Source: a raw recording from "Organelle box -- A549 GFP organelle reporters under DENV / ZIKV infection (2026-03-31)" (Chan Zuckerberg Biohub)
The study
Live A549 human lung adenocarcinoma cells, each well carrying one GFP-tagged organelle marker, were imaged in 3D every 6 h in two uninfected wells, one Dengue-infected well and one Zika-infected well. The collection allows organelles to be compared with and without infection.

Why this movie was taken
It is one of 18 uninfected control fields with this marker (wells A1 and B1), alongside 9 Dengue and 9 Zika fields. Left panel: GFP-tagged SEC61B, an endoplasmic reticulum marker, as the archive's maximum projection, which may not span the whole cell depth; gamma 0.7, fixed contrast, brightest parts may saturate. Right panel: reserved for label-free phase, but phase was not recorded in any of the four frames, so it carries no information. Spinning-disk confocal, 0.352 µm per pixel. Frames are at 0, 6, 12 and 18 h after the first frame; cells may move, divide or detach unseen between them. No virus was added to this well. No correction for bleaching, drift or focus was added. Fields of one well may overlap and are not independent replicates.

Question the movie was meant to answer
Without virus, how do the SEC61B signal and the cells carrying it look over 18 h, and does anything change, as a baseline for the infected wells?

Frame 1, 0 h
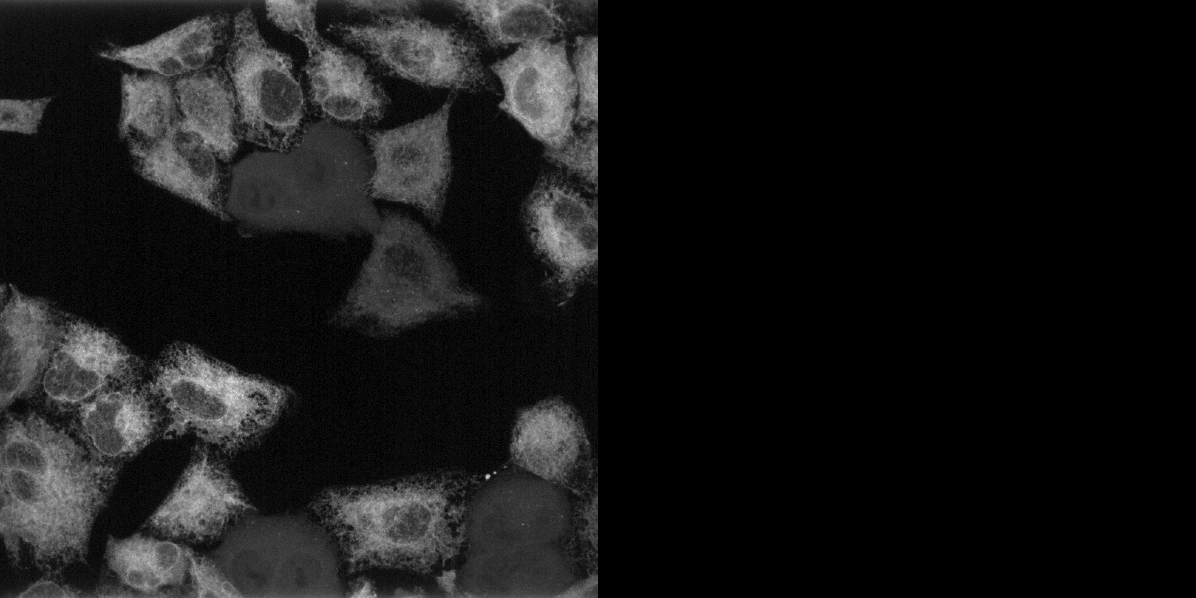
The endoplasmic reticulum (ER) of these uninfected A549 cells is one continuous membrane system: the nuclear envelope, dense membrane around the nucleus, and a network of tubules reaching the cell edge. SEC61B is a small subunit of the Sec61 channel, through which new secretory and membrane proteins enter the ER, so the GFP tag reports where ER membrane lies, not how fast the channel works. In other studies, Dengue and Zika viruses remodel this membrane into replication compartments; this well asks how ER and cells vary over 18 h without them.

At the start, the cells form loose islands with open substrate between them, leaving room to spread, migrate or divide. Most show organised ER: a fine rim around a dim nucleus, brightest signal beside it, and a lacy periphery. In the close-up, one cell's ER skirts a cluster of dark, round gaps near its tip, probably vacuoles or other organelles excluding ER, so such gaps occur without virus. Several nuclei are indented or paired.

Marker level already varies. A few large cells have only faint, smooth signal with no reticulum or clear nuclear rim; they probably express little or no tagged SEC61B, leaving autofluorescence or diffuse GFP, though focal depth could contribute. No cell shows clear mitotic ER.

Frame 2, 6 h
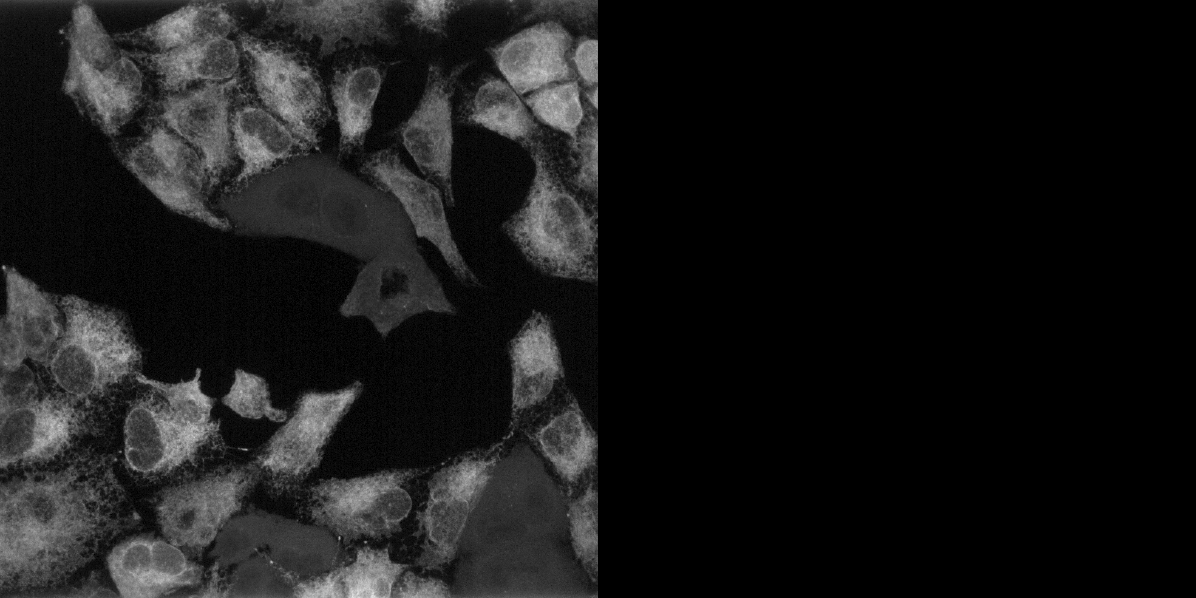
The uninfected cells have rearranged extensively by migrating and changing shape, yet most keep the same ER plan: nuclear rim, dense perinuclear membrane and peripheral network. They have gained little ground, with labelled area rising only from about 59 to 65% of the field. Near the lower-left island, neighbouring cells now share a wide zone of open tubular lattice, probably because their thin margins have spread. The cell with dark gaps can no longer be identified, so their fate is unknown. Two small, compact cells with blunt projections lie near its former position; they could be recent daughters or contracting cells. A close pair of small, bright cells at the upper right more strongly suggests division.

A pointed cell where the moderately dim central cell stood is probably that cell contracted and dividing. It has no rimmed nucleus, only a ragged void about 8 by 12 µm that is darker, relative to the cytoplasm, than the earlier cell's nucleus. Elsewhere, mitotic cells keep SEC61B out of a spindle-sized zone (PMC9066052). It has not rounded up, however, so vacuoles or damage remain possible. The very faint patch beside it shows two nuclei with a thin line between them, probably two abutting cells; neither has a convincing ER rim. There is no obvious field-wide loss of SEC61B signal.

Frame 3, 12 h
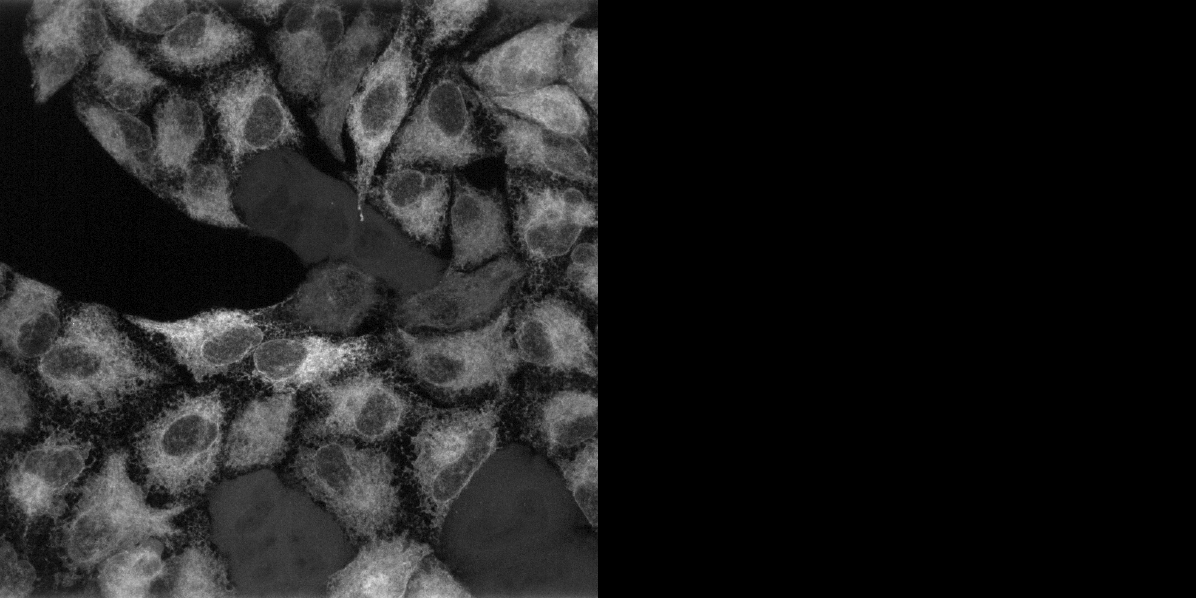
The uninfected cells are closing the open substrate: the islands have merged across the right and centre, leaving one large gap at the left. This is the largest step so far, with labelled area rising from about 65 to 86% of the field. Spreading and migration explain much of it. The field is also more crowded, so division probably contributes, though cells could have entered from outside.

The very faint central patch supports division: it showed two nuclei at 6 h and now shows at least three, one behind a new boundary. Its faintness sets these cells apart from their neighbours, so an added nucleus is more likely a daughter than a newcomer.

The bright upper-right pair has spread and lengthened, as expected of recent daughters. At the gap's lower edge, two bright cells lie nucleus to nucleus with dense ER pointing in opposite directions. This suggests sisters, though their origin went unseen.

Where the pointed cell stood, two moderately dim cells show fine ER texture, nuclei and no comparable void. They match each other in marker level but are about a third brighter than the pointed cell, nearer to the moderately dim cell seen at 0 h. They fit daughters that have rebuilt nuclei and ER after mitosis, but descent is not certain.

The faintest large cells persist, and nuclear rims and peripheral lattice remain intact elsewhere, so ER organisation holds as cells pack together.

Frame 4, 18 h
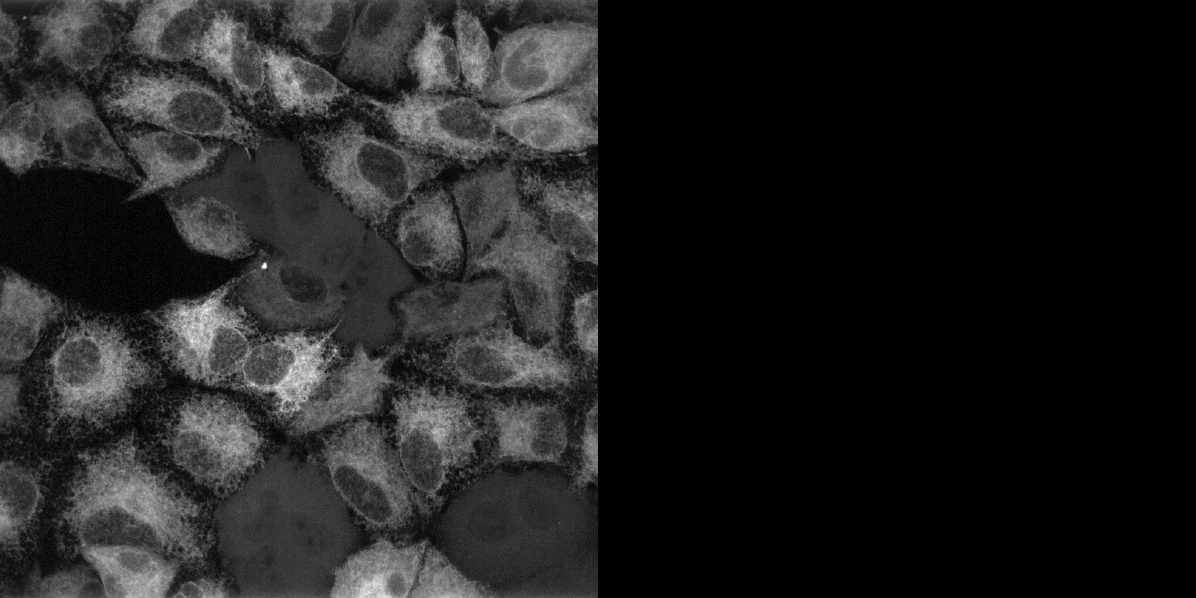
The uninfected cells continue to close the open substrate: cells now occupy the gap's former upper arm, its inner tip has narrowed, and the visible gap has lost about two fifths of its area since 12 h. Migration and spreading probably do most of this, with division or entry from outside possible.

The very faint central patch now resolves into separate cells with four nuclei, against two at 6 h, the firmest sign in this field that cells divided. The bright presumed sisters remain nucleus to nucleus with their dense ER still facing apart, so this polarity can outlast 6 h. The two moderately dim cells have moved apart, and part of a very faint cell now lies between them. The one nearer the gap has a clear nucleus with a fine ER rim and no void, as expected if it is an interphase daughter of the pointed cell. A compact, saturated spot at its edge is new; it could be aggregated marker or debris. Two narrow, adjacent cells at the upper right may be recent daughters.

The faintest cells persist. Across 18 h, shape, neighbours and crowding change far more than ER organisation: median signal over labelled area is nearly constant, and its brighter parts fall only about 7%. Infected-well comparisons must allow for these cell-to-cell differences.

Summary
The endoplasmic reticulum (ER) is one continuous membrane: nuclear envelope, dense perinuclear membrane and peripheral tubules. SEC61B, a subunit of its protein-import channel, marks where this membrane lies, not how actively the channel works. At 0 h, these uninfected A549 cells form loose islands, most with a nuclear rim and lacy periphery; a few large cells carry little or no visible marker. By 6 h, they have migrated and changed shape, and neighbours at the lower left share a wide zone of thin, open lattice. One dim, pointed cell has a dark, ragged void and no rimmed nucleus, probably mitosis. By 12 h, the islands have merged around one large gap; two moderately dim cells stand near that cell's former position, and a bright pair has appeared at the gap edge. By 18 h, cells have narrowed the gap further. Labelled area grows from about 59 to 92% of the field. Migration and spreading explain much of this; division probably adds cells, since a very faint central patch goes from two nuclei to four, but no division was followed through and entry from outside is possible. Most cells keep the same ER plan.

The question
Largely answered for this field. Without virus, SEC61B-labelled ER keeps its nuclear rim, perinuclear density and peripheral network in most cells in all four frames. Median signal over labelled area stays nearly constant; its brighter parts fall about 7%, and by about 5 to 8% in the three other uninfected fields compared, so a drop this small in infected wells need not be viral. What changes is cell shape, position and crowding, most clearly between 6 and 12 h; the other uninfected fields also fill in, though not on the same schedule. Marker level differs strongly between cells throughout, and dark gaps (0 h) and a void (6 h) occur without infection. The movie cannot give division or death rates or follow most cells across 6 h intervals. Thin margins without ER are invisible, so labelled area is not full cell area. Infected fields are needed to identify a viral effect.

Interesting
1. The bright gap-edge pair keeps nuclei together and dense ER facing apart (12 and 18 h). Sisters may inherit mirror-image polarity, or both may polarise away from their contact. The arrangement is clear; kinship is moderately likely. Test with 10-minute imaging plus Golgi and centrosome markers.

2. The faintest cells act as an accidental lineage tracer: the central patch holds two nuclei at 0 and 6 h, at least three at 12 h and four at 18 h, with boundaries appearing between cells. This suggests that very low marker level is inherited through division, rather than marking cells that cannot divide. A faint cell near the field's lower-right corner instead shows two nuclei with no clear border between them and may be binucleate. Confidence is moderate for division, low for binucleation. Test with DNA and membrane dyes, GFP transcript measurement and endogenous SEC61B staining.

3. The pointed cell's void (6 h) precedes two moderately dim cells with nuclei and no void (12 h). Mitotic exclusion of ER from the spindle and chromosomes fits best: the void is darker, relative to cytoplasm, than an interphase nucleus, and a rounded, mitotic-looking cell in another field of this well has a similar void. The lack of rounding and the daughters' brighter signal leave vacuolation or reversible damage open. Confidence is moderate. Test with frequent imaging using histone, vacuole and viability markers.

